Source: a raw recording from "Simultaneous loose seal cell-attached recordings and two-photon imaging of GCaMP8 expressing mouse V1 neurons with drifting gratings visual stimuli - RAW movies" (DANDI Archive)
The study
Neurons in layer 2/3 of mouse primary visual cortex express a calcium sensor from an AAV (synapsin promoter). In lightly anaesthetized mice, two-photon imaging is combined with loose-seal recording of action potentials from one neuron, to test how quickly and reliably fluorescence reports spikes.

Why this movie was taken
It is one of many recordings made to compare sensors (jGCaMP8s/m/f, jGCaMP7f, XCaMP-Gf); it was not chosen for what it shows and may be uneventful. The sensor is jGCaMP8f, brighter when calcium rises. Depth about 137 µm; cell bodies and neuropil. Top: fluorescence. Bottom: dF/F against each pixel's 25th percentile in this clip, black -14.0% to white +135.9%. The recorded putative pyramidal neuron is about 70% from the left and 59% from the top of each panel. Pixels 0.42 µm. Clip 0-32.8 s, 201 frames, each averaging 20 raw frames (122 Hz; about 0.16 s), so faster changes are blurred. Motion and bleaching are uncorrected; tissue movement can also create dF/F signals. Full-field gratings (0.05 cycles/degree, 1 Hz): 270° 1.8-3.8 s, 360° 5.8-7.8, 135° 9.8-11.8, 180° 13.8-15.8, 225° 17.8-19.8, 180° 21.8-23.8, 25.8-27.8 and 29.8-31.8.

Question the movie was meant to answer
Does fluorescence change in the recorded neuron, other cells or neuropil, when, and how does it relate to spikes and gratings?

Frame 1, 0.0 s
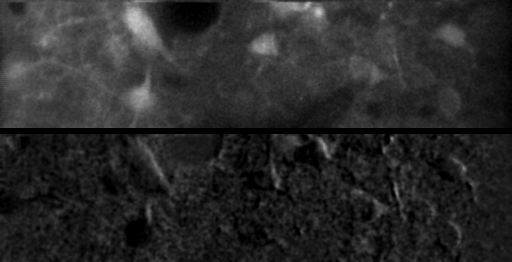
Layer 2/3 neurons of mouse visual cortex are at rest here, before the first grating at 1.8 s. Several somata and their dendrites stand out against a diffuse neuropil of fine axons and dendrites, while a large, dark, sensor-free profile beside the brightest elongated soma is probably a blood vessel. The recorded putative pyramidal cell is one of the dimmer bodies, consistent with low resting calcium, though sensor expression and focus also set baseline brightness.

When such a neuron spikes, voltage-gated channels admit calcium, which binds the calmodulin part of jGCaMP8f and raises its fluorescence; buffering and extrusion then bring it down. In other work this sensor rises within milliseconds and decays within a few hundred, so closely spaced spikes may merge within these 0.16 s averages. The gratings ask which cells prefer which direction, and the loose-seal electrode supplies the true spike times, although no spike trace is shown here.

No soma is clearly and uniformly elevated in dF/F. The positive signal runs as thin crescents along one side of dendrites and cell bodies, with one bright soma below its baseline, a pattern better explained by slight tissue displacement than by calcium entry. The recorded cell's faint edge signal is therefore not evidence of firing.

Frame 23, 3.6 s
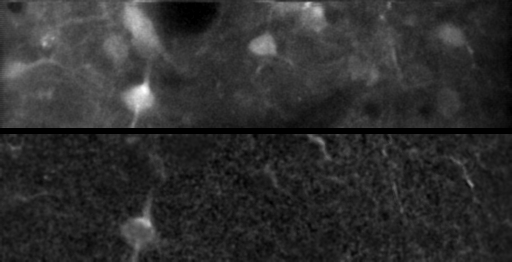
The bright neuron below the elongated soma takes up calcium late in the 270° grating, most likely because it fired a burst of spikes. It stays near baseline at 3.0 s, more than a second after grating onset, then by 3.6 s its soma and the dendrites above and below it brighten together by about 30%. A rise that fills one cell's outline while its neighbours stay flat is hard to explain by tissue movement. The soma's rim and dendrite base rise more than its centre, as expected if the sensor is largely kept out of the nucleus. The delay could mean a preferred phase of the drifting grating or spontaneous firing; one event cannot separate these.

A dim round cell to the right of the recorded neuron had already appeared as a faint ring at 2.6 s, 0.8 s into the grating, and was nearly gone by 3.0 s, probably a brief firing event.

The recorded cell shows no clear rise, so there is no fluorescence sign of strong firing, though a single spike might be missed. The neuropil lifts by about 6% at 3.6 s, together with the bright neuron, so that cell's firing may ride on a small rise in local network activity. The edge crescents, and this neuron's early below-baseline signal, faded gradually from before the grating, supporting slow tissue settling.

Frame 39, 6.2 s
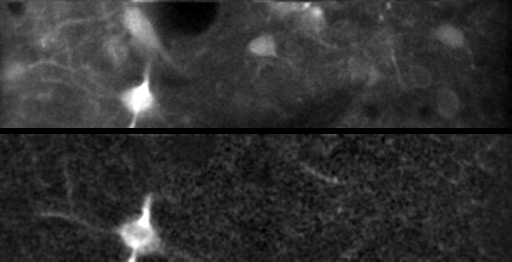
The bright neuron fires again, most strongly at 6.2 s, about 0.4 s into the 360° grating. Its soma and thick dendrites brighten far beyond the 3.6 s event, probably because more spikes occurred in close succession. The climb starts early: soma and upper dendrite are already rising at 5.7 s, around grating onset and barely leaving time for a visual signal to reach cortex, then accelerate through 6.1 s. The grating may therefore have strengthened an episode that was already beginning.

Around 4.8 s, between gratings, this neuron has a smaller rise, the dim round cell beside the elongated soma brightens across its body by nearly 50%, and a soma at the field's upper edge fills more weakly; all have mostly faded by 5.4 s. The neuropil lifts by 6–7% at the same time. Such joint activity without a grating probably reflects spontaneous network drive, and makes a purely visual account of the neuron's events less secure.

At 6.2 s a thin dendrite reaching the active soma also brightens, perhaps with spike-driven calcium, but other fine processes sharpen and a distant dendrite appears, so a focus shift probably contributes. Edge crescents strengthen again at 4.4–4.9 s, so tissue movement recurs rather than simply settling, as I suggested earlier. The recorded cell shows no clear rise, while the neuropil lifts by about 8%, which a focus shift could partly explain.

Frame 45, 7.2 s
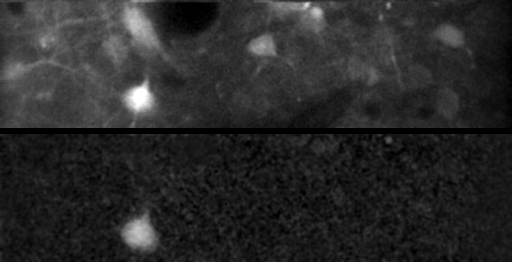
The bright neuron's calcium peaks at about 6.4–6.7 s, then falls while the 360° grating is still on, so firing has probably slowed or stopped. Its dendrites are almost at baseline by 7.2 s while the soma stays raised, as expected of thin processes that clear calcium quickly because they have much membrane per volume. The soma's centre first lags its rim, then fills and stays bright. My earlier nuclear-exclusion reading was therefore too simple: some sensor probably lies in the nucleus, where calcium enters and leaves slowly, although out-of-focus light may contribute and the display clips the peak. One grating cycle after 6.2 s, no second burst is evident.

A dim cell farther right than the recorded neuron brightens around its rim at 6.4 s and largely fades by 6.7 s, most likely a brief firing event. Edge patterns then show that movement continues, and may also explain the fine dendrites' signals. The recorded cell shows no clear rise. The neuropil's lift, still about 8% at 6.4 s, drains away to about 1% by 7.1 s with the grating still on, so whatever drove it did not last through the stimulus.

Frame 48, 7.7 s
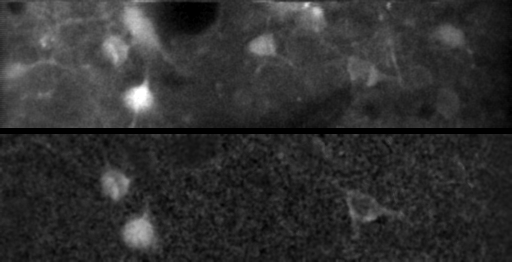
The recorded neuron now gives its first clear calcium signal, and the electrode on it logs spikes starting at this moment. It is flat through 7.5 s, and by 7.7 s, about 1.9 s into the 360° grating, its rim and the processes leaving it brighten together. The thin cytoplasmic rim outshines the centre, as expected if a largely sensor-free nucleus fills it. Such an abrupt rise around the whole cell, without similar outlines on its neighbours, argues against movement. The number of spikes cannot be read from the fluorescence alone, and one event near the grating's end does not establish tuning.

The round cell beside the elongated soma was active first: a patch at its base brightens at 7.4 s, then the whole body climbs through 7.7 s to about 55%, probably from repeated spikes. Its patchy interior may reflect nucleus and organelles.

The bright neuron's fall is interrupted: its soma and proximal dendrite both rise by about 12–14% at 7.5 s, so weak renewed firing is likely. The neuropil climbs from about 1% at 7.2 s to 8% at 7.7 s while the vessel stays dark, so these cells probably share a rise in network activity.

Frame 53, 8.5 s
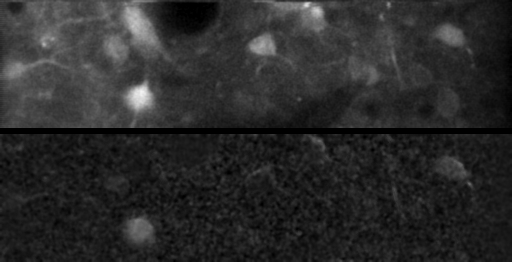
The recorded neuron's calcium signal ends quickly, so its firing was a brief episode at the end of the 360° grating. Its rim and dendrite base are brightest at 7.9 s, fitting the six spikes the electrode logged between 7.7 and 7.9 s. By 8.0 s the cell stands only about 10% above its surroundings, as faint patches, and it has largely cleared by 8.5 s.

The cell at the far right then fires at least twice, starting around the grating's end at 7.8 s. Its rim brightens by 8.0 s, dims, and brightens again at 8.4 s together with a process. Between peaks the soma is weak and more even, probably because cytoplasmic calcium clears before nuclear calcium. This could be an offset response or spontaneous activity.

The round cell falls almost to baseline, while the bright neuron's soma fades slowly with its dendrites already near baseline, consistent with slower clearance. The neuropil keeps lifting to about 9% at 8.0 s, most strongly around the recorded and far-right cells, and falls back by 8.5 s. Because it crests just after the grating and spans several firing cells, it probably marks a passing wave of network activity, which the two right-hand cells joined one after the other. Edge signals on other cells at 8.5 s still look like movement.

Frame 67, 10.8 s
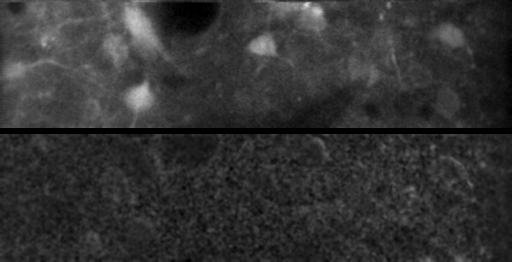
The neuropil climbs steadily during the 135° grating, probably as many axons and dendrites become active together. Its signal is near 1% through 10.0 s, then by 10.5–10.8 s, 0.7–1.0 s after grating onset, it reaches 7–10% across the field and becomes patchy near and to the right of the recorded cell. The sensor-free vessel stands out as a darker disc, so the rise is confined to labelled tissue, though a focus change could contribute. Similar lifts came without a grating, around 4.9 and 8.0 s, so this timing suggests visual drive without proving it. In other work, neuropil in mouse visual cortex both follows gratings and fluctuates independently of them, coherently over at least 200 µm [PMC5519560].

A punctum below the far-right cell flashes at 10.5 s and is gone by 10.8 s, perhaps calcium in a bouton or spine. A dim round profile left of the bright neuron also rises above the neuropil by 10.5–10.8 s, either active or shifting into focus.

The recorded neuron shows no distinct rise above its surroundings. The bright neuron's soma reaches near baseline only by 10.0–10.8 s, and the far-right cell has faded by 9.3–9.7 s, leaving an edge crescent typical of movement.

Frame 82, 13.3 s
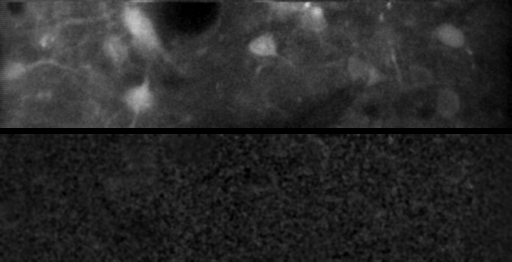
The recorded neuron fires during the 135° grating and again just after it. At 11.2 s, 1.4 s after grating onset, its rim and the base of its process brighten about 12% above the raised neuropil; the electrode logged three spikes at 11.1 s. The signal is gone by 11.6 s, then a similar one returns at 12.1 s, 0.3 s after offset, when two spikes were logged. That one is more even across the soma, with a bright spot at the process base, as expected if its average caught a decaying cytoplasmic signal plus slower nuclear calcium. The spacing of about 1 s resembles the 1 Hz cycle, but two events cannot establish phase locking.

The neuropil reaches its highest level so far, about 12%, at 11.0–11.3 s, with the strongest signal around and right of this neuron, and falls to 3% by 11.8 s with the grating still on, so the shared drive was brief. The round cell beside the elongated soma rises at 12.1 s, and the dim profile left of the bright neuron at 12.8 s, both probably firing. The neuropil lifts again by 7–8% at 12.8 s, without a grating. A streak along the far-right cell's lower edge flashes in that single average; no neighbouring edge changes with it, so brief calcium in a fine process is as likely as movement. By 13.3 s all are near baseline, so the tissue is quiet before the next grating.

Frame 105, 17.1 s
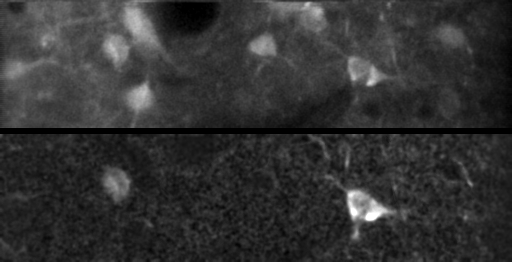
The recorded neuron now produces its strongest calcium signal so far, from a burst of ten action potentials that the electrode logged at 17.0 s, and it does so without a grating: about 1.2 s after the 180° stimulus ended and 0.8 s before the next. It is still flat at 16.9 s. By 17.1 s its cytoplasmic rim, the bases of its processes and thinner processes leading away from it are bright, while the nucleus-filled centre is dimmer. That pattern fits spike-driven calcium reaching soma and dendrites. The base of its right-hand process reaches display white, so the peak may be clipped.

The round cell beside the elongated soma fires first: it rises at 16.7 s and is already at 56% by 16.9 s, while the recorded neuron is flat. It also led by about 0.3 s around 7.4–7.7 s. The two may join the same spontaneous network event in sequence, but a few coincidences do not prove it.

During the 180° grating activity is sparse but present. The recorded neuron's outline brightens faintly for one average at 14.4 s, about 6% above its surroundings, when a single spike was logged. A previously invisible soma between the bright neuron and the triangular cell fills to about 40% at 14.9 s, together with a thin process beside the elongated soma, and the round cell rises at 15.4 s. Tissue movement recurs here too, but does not explain filled somata. The neuropil lifts by up to 7% late in the grating and to 9% with the burst.

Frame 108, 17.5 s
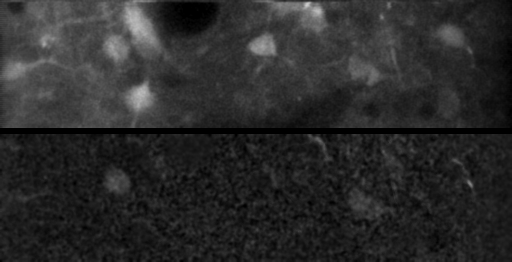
The recorded neuron stops its strong firing and clears most of its calcium within about half a second, all before the 225° grating at 17.8 s. Its rim has already dimmed by 17.2 s, while the base of the right-hand process stays brightest and two thin processes remain visible. By 17.4 s a weaker, even signal fills the soma, and by 17.5 s it has fallen to about a fifth of its peak. This change from bright rim to even soma, with the centre now slightly outshining the rim, fits cytoplasmic calcium being extruded first, with slower nuclear calcium left behind. The electrode logged no further spike in this interval, so the fall shows clearance and sensor decay alone, with a half-time near 0.25 s.

The round cell beside the elongated soma stays near 50% through 17.2 s, then halves by 17.5 s. Having started earlier, it holds its plateau for about 0.3 s, most simply because it kept firing; once it falls, it does so about as fast as the recorded neuron, so slower buffering need not be invoked.

Thin arcs beside other cells persist or flicker without such a decay, so movement or focus shift remains likelier there. The neuropil sinks from about 9% to 3%, so the network event that accompanied the burst is ending.

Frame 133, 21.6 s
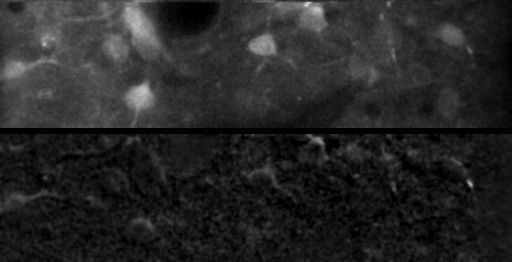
The recorded neuron is almost silent through the 225° grating (17.8–19.8 s) and the pause after it. The weak central signal left from its burst blends into the surrounding neuropil by about 18.5 s, and its soma and processes do not brighten together again. The electrode logged one spike at 17.9 s and one at 21.0 s, and neither gives a recognisable signal: the first is buried in the decay, the second passes while the tissue is shifted. Its largest calcium signal so far therefore came without a grating, so spontaneous or network drive probably accounts for some of its firing, and one weak trial does not show that it rejects 225°.

Other elements are active during this grating. A thin process beside the elongated soma flashes at 18.5 s to over 40% and is nearly gone by 18.9 s, too brief and too local for drift, so it is probably dendritic calcium. The dim round cell left of the bright neuron rises at 19.2 s. The neuropil lifts twice, by about 7% at 18.5 s and 9% at 19.2 s. At 19.7 s a small punctum appears below and right of the recorded cell, and a soma at the right edge brightens weakly. From 20.0 to 21.6 s the neuropil stays near zero, the longest lull so far.

Crescents on several cells nearly vanish at 19.4–19.7 s, then strengthen together at 20.3–21.0 s along with the straight process right of the recorded cell. Such shared, same-sided changes point to tissue movement rather than synchronous firing.

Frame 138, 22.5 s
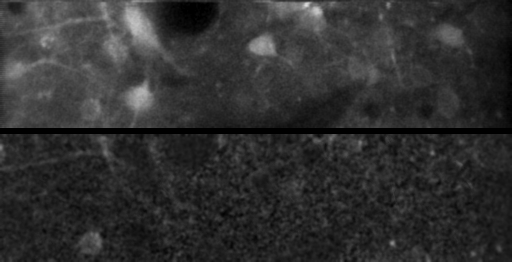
The 180° grating that starts at 21.8 s is now accompanied by activity in part of the local network. By 22.5 s, 0.7 s after onset, the dim round cell left of the bright neuron brightens across its whole body, most likely because it fired. A long thin process and a thicker one beside the elongated soma brighten too, probably dendrites carrying calcium whose cell bodies may lie outside this plane. Another thin process near the ring-like body at the left had already flashed at 22.0 s, fading almost completely by 22.1 s, which suggests a brief dendritic event.

The neuropil lifts weakly at 22.5 s, with the vessel slightly darker and a few puncta to the right. This resembles the 135° response in timing, but one sample cannot rule out a small focus change.

The edge crescents nearly vanish by 22.3 s as the tissue returns toward its usual position, so they cannot explain the filled soma. The recorded neuron stays flat, with no sign of a burst.

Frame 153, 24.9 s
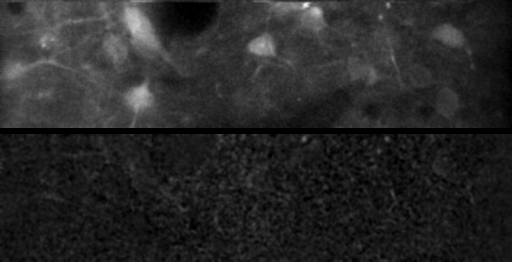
The local activity that accompanied the 180° grating dies away before the grating ends at 23.8 s. The round cell left of the bright neuron falls by a third by 22.8 s, lingers at a weak level until 23.1 s, and is near baseline by 23.5 s. That is slower than the recorded neuron's clearance after its burst, so a few further spikes probably kept it raised. The neuropil's weak lift persists at 23.0 s and is mostly gone by 23.3 s, so any shared drive probably came early in the stimulus.

The long thin process and the thicker one beside the elongated soma remain clear through 23.0–23.1 s before fading, but they drop out at 22.6–22.8 s and return. Calcium decay alone would not flicker like that, and other fine processes drop out of view as well, so my earlier dendritic-calcium reading is less secure: a focus shift probably contributes.

The recorded neuron stays flat through the grating's end and afterwards, with no sign of strong firing, and no spike was logged. After 23.8 s, only thin edge streaks and fixed bright puncta reappear, most likely from tissue movement.

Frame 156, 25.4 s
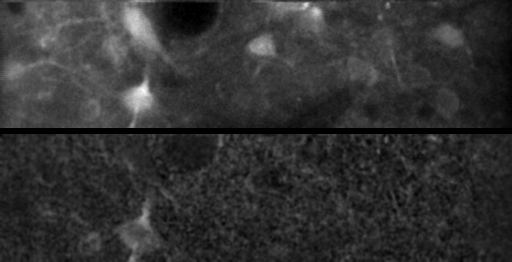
The bright neuron below the elongated soma fires again, most likely a short burst, about 0.4 s before the next 180° grating. It is near baseline through 25.1 s, with only a faint trace along its upper dendrite at 25.3 s. By 25.4 s the soma and the dendrites above and below it brighten together. The dendrite bases rise more than the cell's centre, as expected early in an event, when calcium enters thin, membrane-rich processes quickly and reaches the nucleus late. With no grating on, this supports spontaneous or network drive for at least some of its firing.

The round cell to its left appears as a ring at the same moment, so it probably fired too, although a focus shift could help reveal it. The neuropil climbs from about 2% at 25.1 s to 10% at 25.4 s, leaving the vessel darker, a lift nearly as large as the one during the 135° grating. Such lifts therefore need not be visual. In other work under anaesthesia, neuropil fluorescence follows the cortex's slow alternation between active and silent states [PMC9950142], which is a plausible source here, though edge streaks at 25.3 s show that movement may contribute. The recorded neuron shows no distinct rise above its surroundings.

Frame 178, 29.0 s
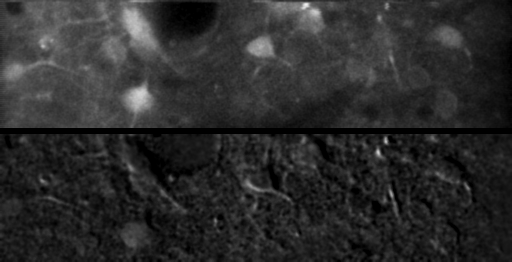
The bright neuron's episode grows into a strong burst that began before the 180° grating. Its soma is already at about 80% by 25.7 s and reaches display white with both main dendrites by 25.9–26.2 s, so vision may have added spikes but did not start the episode; the two earlier 180° trials showed no matching response. By 26.6 s calcium has fallen and the soma is evenly filled. By 27.2 s the dendrites are almost flat while a round central signal persists, consistent with slow nuclear clearance.

Two other cells probably fire during this grating. A dim round cell right of the recorded neuron brightens as a ring at 27.2–27.4 s and is nearly gone by 27.9 s. A cell at the field's right edge fills abruptly by 27.1 s, holds about 45–50% until 27.9 s and fades by 28.4 s, a plateau that suggests sustained firing until about the grating's end. The recorded neuron stays flat. The neuropil, already at 12% at 25.6 s before the grating, falls and then lifts again to about 10% at 27.4 s as those two cells fire.

Fine processes sharpen at 26.1 s, perhaps partly through a focus shift, but a curved thin process beside the bright soma rises and falls with this burst as it did at 6.2–6.6 s, so it probably carries that neuron's dendritic calcium. The bright neuron's soma nearly fades by 28.4 s but reappears at 29.0 s without its dendrites as edge streaks strengthen, so displacement is likelier than new firing.

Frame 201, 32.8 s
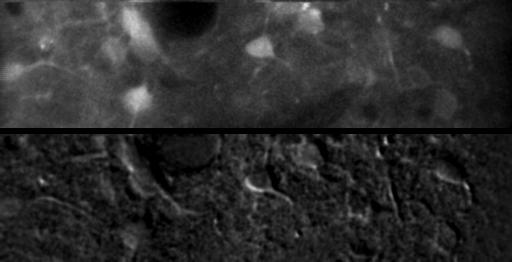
A branched dendrite beside the elongated soma takes up calcium during the last 180° grating. Its trunk brightens abruptly by 30.2 s, 0.4 s after onset, and its long side branch by 30.3 s. By 30.7–30.8 s the trunk reaches display white and thinner daughter branches light up too. It then loses half its gain in about 0.4 s, so by 31.5 s, with the grating still on, the trunk keeps about a third and the side branch only a faint trace. Such a spread through connected branches fits calcium entry better than movement. Back-propagating spikes from a soma outside the field are likely, but a local dendritic spike is possible. If this is the process seen at 22.5 s, I discounted dendritic calcium too strongly there.

The round cell left of the bright neuron also reappears as a ring at 30.3 s, peaks at 30.7 s and weakens by 30.8 s. This echoes its 22.5 s response, but its 25.4 s activity preceded a grating, so tuning remains unproven.

The recorded neuron shows only short edge streaks that persist to 32.8 s without decaying, like the crescents elsewhere; the whole tissue has shifted sideways by about 0.7 µm since 29 s, and no spike was logged, so displacement explains them. The neuropil lifts from 5% at 30.0 s to about 11% at 30.7 s, in step with the dendrite and the round cell, although the displaced tissue makes this less certain than earlier lifts.

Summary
Spiking neurons admit calcium, which brightens jGCaMP8f until buffering and extrusion restore baseline. Across these 33 s, visual cortex produced brief activity in a scattered set of cells, riding on repeated neuropil lifts of about 5–12% that came with and without gratings. The bright elongated soma showed no convincing response.

The recorded neuron rose at 7.7–7.9, 11.2 and 12.1 s, then most strongly at 17.1 s, and cleared within about half a second. The bright neuron below the elongated soma rose at 3.6 and 4.8 s, peaked around 6.4–6.7 s and burst again from 25.4 to about 26.2 s. The round cell beside the elongated soma fired at 4.8, 7.4–7.7, 12.1, 15.4 and 16.7–17.2 s; a dimmer one left of the bright neuron around 12.8, 19.2, 22.5, 25.4 and 30.3–30.7 s. Others fired once or a few times (6.4, 8.0–8.4, 14.9, 27.1–27.9 s), and a branched dendrite lit up at 30.2–31.5 s.

One-sided crescents, strong at 0.0 and 32.8 s, reflect tissue movement of up to about 0.7 µm.

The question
Fluorescence changes in the recorded neuron, other somata and neuropil. The electrode's spikes explain every clear rise in the recorded neuron. Peak signal above its surroundings was about 74% for ten spikes at 17.0 s, 23% for six at 7.7–7.9 s, and 12–13% for three (11.1 s) and two (12.1 s). One spike at 14.4 s gave a faint 6%, while those at 17.9 and 21.0 s were not detectable. Bursts are thus reported reliably, single spikes not at this averaging, and 0.16 s averages hide the fine timing.

The grating relation is loose. Most spikes fell outside gratings or near their ends, and none during the last three 180° trials. Neuropil was only slightly higher during gratings (5.3% against 3.7%) and rose clearly in about three of eight; large lifts also came at 8.0, 17.1 and 25.4 s without one. Focus shift may contribute, but the dark vessel did not follow them. Only 180° was repeated, so tuning cannot be judged.

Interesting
1. The recorded neuron's bursts coincided with neuropil lifts (8.0, 11.2, 17.1 s), whereas its lone spikes at 17.9 and 21.0 s fell in troughs. In a second mouse recorded with this sensor, neuropil was also higher around spikes (about 12% against 5%) but not during gratings. The slow active and silent states of anaesthetised cortex, which neuropil fluorescence follows in other work [PMC9950142], are a plausible cause. Confidence is moderate; simultaneous field-potential recording would test it.

2. The round cell began firing about 0.3 s before the recorded neuron around 7.4–7.7 and 16.7–17.1 s, and alongside it at 12.1 s, but also rose without it at 4.8 and 15.4 s. They may be recruited in sequence by the same network event. Confidence is low with three pairings; longer motion-corrected recordings with shuffled-time controls would test this.

3. In both the bright and the recorded neuron the soma's centre outlasted its rim (7.2, 17.4–18.0 s), though the recorded neuron's centre was dimmer at its peak. Some sensor probably lies in both nuclei, perhaps more in the bright cell. Confidence is moderate, as out-of-focus light could contribute; a nuclear marker with z-stacks, or a nuclear-excluded sensor, would test it.

